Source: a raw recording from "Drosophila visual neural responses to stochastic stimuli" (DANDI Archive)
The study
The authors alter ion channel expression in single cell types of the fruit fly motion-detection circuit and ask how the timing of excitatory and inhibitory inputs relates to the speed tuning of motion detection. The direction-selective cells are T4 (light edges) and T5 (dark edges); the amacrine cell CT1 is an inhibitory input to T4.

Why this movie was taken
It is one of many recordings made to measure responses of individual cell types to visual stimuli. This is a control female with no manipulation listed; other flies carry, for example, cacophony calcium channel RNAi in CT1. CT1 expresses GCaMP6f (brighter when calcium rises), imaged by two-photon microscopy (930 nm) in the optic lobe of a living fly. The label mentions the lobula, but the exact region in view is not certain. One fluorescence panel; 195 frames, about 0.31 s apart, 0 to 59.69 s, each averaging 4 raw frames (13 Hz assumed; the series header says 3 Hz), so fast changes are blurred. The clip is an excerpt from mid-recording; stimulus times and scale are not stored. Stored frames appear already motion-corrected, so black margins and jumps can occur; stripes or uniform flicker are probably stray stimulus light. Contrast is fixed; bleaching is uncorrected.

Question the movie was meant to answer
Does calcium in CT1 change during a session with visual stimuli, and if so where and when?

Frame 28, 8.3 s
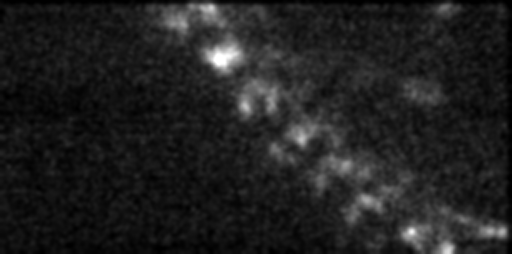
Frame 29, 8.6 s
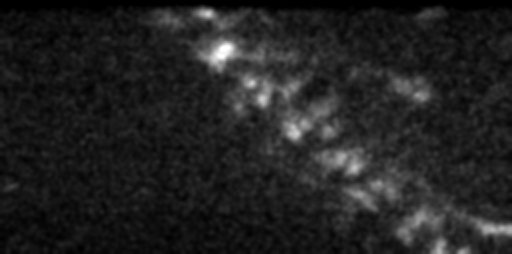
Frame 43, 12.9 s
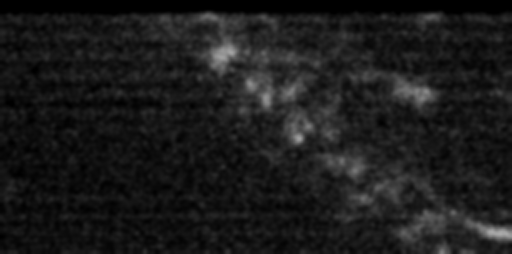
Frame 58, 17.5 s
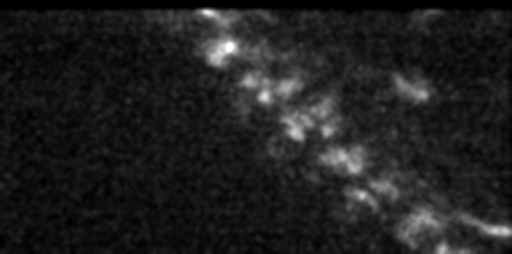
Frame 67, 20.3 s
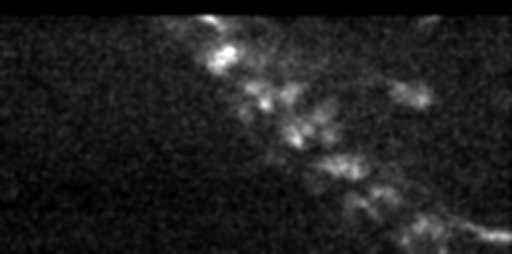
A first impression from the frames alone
CT1 terminals lose about half their signal together and then recover, showing a maintained calcium level that can be suppressed. Seen: from 12.3 to 13.2 s every cluster dims, including the brightest, and at 13.5 s the off-row patch is about as bright as the best terminal. The neurite and patch keep their brightness. The paired-spot view is comparable at 10.2, 12.9 and 17.5 s, so a change of plane does not easily explain it, and the recovery excludes bleaching. No column leads at 0.3 s sampling. Known from earlier work: CT1 terminals are electrically almost isolated, and lobula CT1 calcium falls to bright bars. Inference: the terminals hold a sustained calcium level, and so perhaps tonic GABA release, which a shared input withdraws. Disinhibition of T4 or T5 would then be part of the signal. The fall begins within about a second of the second stripe block.

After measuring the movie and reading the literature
Fly neuron's terminals briefly dim together by half
Once in a one-minute recording from one fly, all ten measured spots along a row of an inhibitory visual neuron's terminals lost about half their calcium-sensor glow together and recovered within about two seconds, while a bright fibre segment and a patch beside the row hardly changed; the cause is unknown.

CT1 is a single wide-field inhibitory neuron whose terminals serve the motion detectors column by column (established; its compartmentalisation is noted in the paper opened). Did all its visible terminals really dim together, and what does that mean?

The limits come first. This is one event in one fly. It occurred at one of six stimulus-block changes, and none of five other movies shows a fall of its size. Stimulus, behaviour, transmitter release and a calcium-insensitive marker were not recorded, so the cause and the proposed disinhibition of T4 or T5 cannot be tested here.

The dimming itself is real. At frame 44 the six terminals stood at 0.39-0.56 of their preceding level, and the row mean was back by frame 48. Because the preparation moves in depth, I compared each frame with frames of the same spatial pattern. All ten row regions stood at 0.47-0.65 in frames 44-45, and eight lay below anything else in their own record at both frames. Matching only to similar stimulus blocks, or on neurite, patch and margin, gave 0.54-0.60. Background light was steady and recovery was full, which excludes laser change and bleaching. Defocus is unlikely but not zero: frame 44 is the most displaced frame. Averaging or excerpting could not produce a fall in area means, though the excerpt hides how often it happens.

The far-end neurite and patch stayed at 0.92-1.01. However, two thinner processes fell by up to 22%, and nothing shows that neurite and patch belong to this cell or can respond, so sparing is only partly shown.

A reversible loss of half the signal implies a maintained calcium level beforehand. That is inference, and a pH change is not excluded.

Stray light alternates between flicker and steady stripes every 32.5 frames or so, and the fall follows one such change. The other five changes gave +0.04 to -0.16, against -0.43. Either that block had unusual content, or a shared input unrelated to the stimulus acted; I rate these equally. After depth matching, smaller row-wide falls (0.80-0.91) remain in one control and in the cacophony-RNAi fly, and row-wide rises occur in three controls, one after stray light had gone out. An apparent smaller repeat in a fourth control vanished on matching.

Falls of calcium in lobula CT1 terminals to bright bars, with disinhibition of T5 proposed, are already published (PMC8371135). What remains new is the row-wide extent of one fall. The source paper could not be opened. Aligning whole sessions to stimulus logs, with a red marker and recorded behaviour, would decide.

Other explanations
1. Z-motion or defocus (about 7%). For: the plane jitters, frame 44 has the largest margin (16 px, beyond the 14 px sampled elsewhere) and the poorest pattern match in the dip (r 0.84), and raw neurite and patch dip there. Against: frame 45 has margin 11, match 0.88 and ratio 0.55; three matching schemes agree; frames with margins of 12-14 are bright.
2. Laser, detector or stray light (<2%): background, neurite and patch unchanged.
3. Bleaching (<1%): full recovery.
4. Averaging four raw frames, 1 px smoothing, stored motion correction or the excerpt (<3%): these blur time and space but conserve area means apart from lost edges; terminals D and E lie well inside the frame and fall too. Excerpting cannot create the fall but hides how often it occurs. Single-plane projection leaves out-of-plane terminals unseen.
5. Non-calcium quenching in the terminals, such as a pH shift (about 7%): not excluded.
6. Neurite and patch from another cell, or unable to respond (about 40%): this weakens the sparing claim, not the dip. Outside the dip the depth-matched row correlates 0.18 with neurite and 0.26 with patch but 0.45-0.56 with the two thinner processes, which may carry part of the signal or scattered light from terminals.
7. A stereotyped block-onset response: disfavoured by 5 of 5 other onsets being much smaller, though block contents are unknown.

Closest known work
Nearest, PMC8371135 (opened): GCaMP6f in CT1 terminals of lobula layer 1 rises to dark bars and falls to bright bars at the same place, with rises in the surround; disinhibitory ON input to T5 is proposed. Same: calcium decrements in CT1 terminals, and the disinhibition idea. Differs: theirs are local, averaged and stimulus-defined. Left as new: one row-wide fall by about half, little shared by the far-end neurite and patch.
PMC10168698 (opened in part): brain-wide activity follows walking, GABAergic neurons included. Same: a shared non-visual modulation is plausible. Differs: mostly increases; no CT1 result in the passages read.
PMC9651947 (not opened, abstract): shared gain and locomotion signals in visual projection neurons; different cells.
PMC12548851 (not opened, abstract): CT1 wiring on T5; anatomy.
CT1 compartmentalisation: known here only as a citation within PMC8371135; the original was not found.

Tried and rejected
Depth regression (pattern PCs, margin, shift): explains 15% of row variance and leaves the dip at 0.56.
Stray-light brightness as luminance: r = 0.39 at one-frame lag in flicker blocks, at most 0.22 at others; not trusted, as stray light may contaminate the row.
Stripe phase against row, surrogate test: main r = -0.31, p = 0.23. Only the cac-RNAi movie is significant (r = 0.64, p = 0.02, uncorrected over six), with opposite sign.
Onset-locked mean of the other five blocks: no reliable effect.
Leading column: C, D, E and F cross half-fall about 0.7 frame before A and B; not interpretable at this sampling and jitter.
My earlier use of rec_15982763 frame 22 as a smaller repeat, and my earlier statement that thin processes stay near 1: both dropped after a check.
First registration script failed, rerun as a check. Stimulus phase was not reliable in rec_15983095 and rec_15982199.

